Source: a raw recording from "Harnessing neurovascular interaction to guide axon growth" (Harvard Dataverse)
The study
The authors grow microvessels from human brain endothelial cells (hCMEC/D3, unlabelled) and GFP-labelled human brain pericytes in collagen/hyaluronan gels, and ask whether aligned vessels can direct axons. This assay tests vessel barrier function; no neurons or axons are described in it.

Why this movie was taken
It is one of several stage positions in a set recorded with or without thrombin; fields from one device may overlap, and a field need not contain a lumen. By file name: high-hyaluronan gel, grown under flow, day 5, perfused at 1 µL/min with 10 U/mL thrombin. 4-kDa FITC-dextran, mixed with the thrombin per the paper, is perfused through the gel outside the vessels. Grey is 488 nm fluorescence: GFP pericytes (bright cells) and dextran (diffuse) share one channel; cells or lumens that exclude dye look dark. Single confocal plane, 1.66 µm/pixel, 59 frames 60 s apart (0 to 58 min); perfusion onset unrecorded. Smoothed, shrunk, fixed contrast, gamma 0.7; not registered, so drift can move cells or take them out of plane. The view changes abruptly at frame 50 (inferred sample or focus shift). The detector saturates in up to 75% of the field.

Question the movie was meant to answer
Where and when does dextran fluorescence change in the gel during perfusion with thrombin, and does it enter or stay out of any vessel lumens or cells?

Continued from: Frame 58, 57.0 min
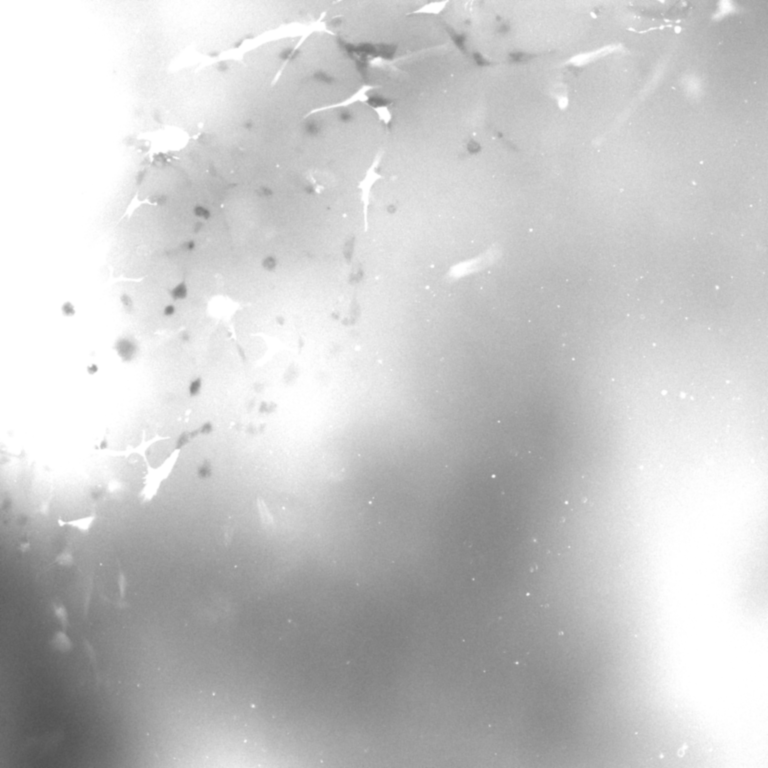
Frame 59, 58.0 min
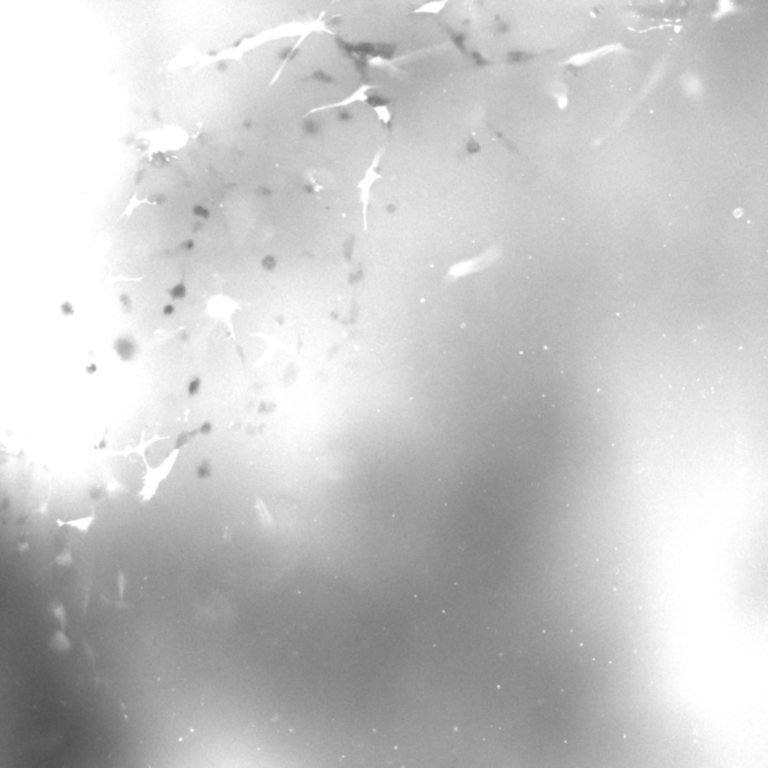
Dextran has almost stopped changing in the cell-bearing gel, and little else happens in this last minute. The matrix among the upper pericytes holds the level it reached at about 55 min, above its brightness before the second surge, so supply and removal of dye there are probably close to balance. The left edge stays saturated and could hide further change. On the pericyte-poor side, brightness falls only slightly while particles take up a new arrangement again, so fluid is probably still moving and slowly carrying dye away.

The unlabelled cells, probably endothelial, remain dark after about 50 minutes in dye, including those beside the arched pericyte and the thin-armed ones near the top. Their membranes therefore probably still hold. The pericytes keep their branches and shift only slightly as a group, so no thrombin-driven retraction is visible.

This field shows dye loading and clearing in gel around intact cells. With no identifiable lumen, it cannot show whether thrombin opened an endothelial barrier.

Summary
Human pericytes and unlabelled, probably endothelial, cells share a gel that dextran entered in pulses. After a faint haze at 2 min, dye flooded the field at 7 min, too fast for diffusion across it alone, and its densest band lost saturation by 8 min. From 9 to 28 min dye accumulated at the upper left until it saturated. The pericyte-poor side, probably fluid, dimmed to about 18 min, with the nearest gel dimming too, then refilled unevenly through 48 min. A brief pulse crossed the gel at 31 to 32 min. A second flood came at 49 min; much of the fluid lost saturation by 50 min, while the gel dimmed until about 55 min and then levelled off.

The unlabelled cells excluded dye wherever they were in focus. The gel slid smoothly through focus and sideways by tens of micrometres, turned back at about 28 min, and by 58 min the upper cells best matched those at 12 to 13 min. Cells kept place and focus across the 49-minute step, and neighbouring fields flooded in the same minute, mostly in cell-free space. Bulk flow is therefore the likelier cause of both floods than a focus shift.

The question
The movie answers this partly. Fluorescence rose faintly at 2 min and strongly across the field at 7 min, then mainly at the upper left (9 to 28 min) and in the pericyte-poor side (about 18 to 48 min), with a brief gel pulse at 31 to 32 min and another flood at 49 min. Saturation and focal movement prevent reading these changes as dye concentrations. Dye stayed out of individual unlabelled cells, best seen at 9, 48 and 58 min; paler interiors at 28 and 49 min were probably defocus or glare. Pericyte uptake cannot be judged because GFP shares the channel. No lumen was identified in any frame, so the vessel barrier question is not answered. Without a matched untreated comparison, no change can be credited to thrombin, and hCMEC/D3 layers form only moderately restrictive barriers in other work (PMC7449095), so a leak alone would not implicate it.

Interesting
First, pericytes kept long branches through about 50 minutes after dye arrived; one spindle-shaped pericyte that stayed in focus measured about 130 to 145 µm from 16 to 54 min. They may resist thrombin, or the matrix may hold their shape. My confidence is low to moderate, because one cell is a small sample and thrombin exposure was not measured. Z-stacks of the same cells with and without thrombin, plus a myosin activity stain, would test this.

Second, dark cells lie against pericytes, and by 57–58 min some near the top almost touch through thin processes. They could be short endothelial cords that have not formed lumens. I am fairly sure of the closeness in this plane, but unsure of cell identity or junctions. CD31, VE-cadherin and lumen staining in 3D would tell.

Third, gel and adjoining fluid loaded unevenly and in bursts, so cells may meet thrombin at different times and doses. Uneven loading is likely; its effect on cells is a guess. An inert dye in a second colour, unsaturated z-stacks and a calcium reporter for PAR1 signalling could map dose against response.

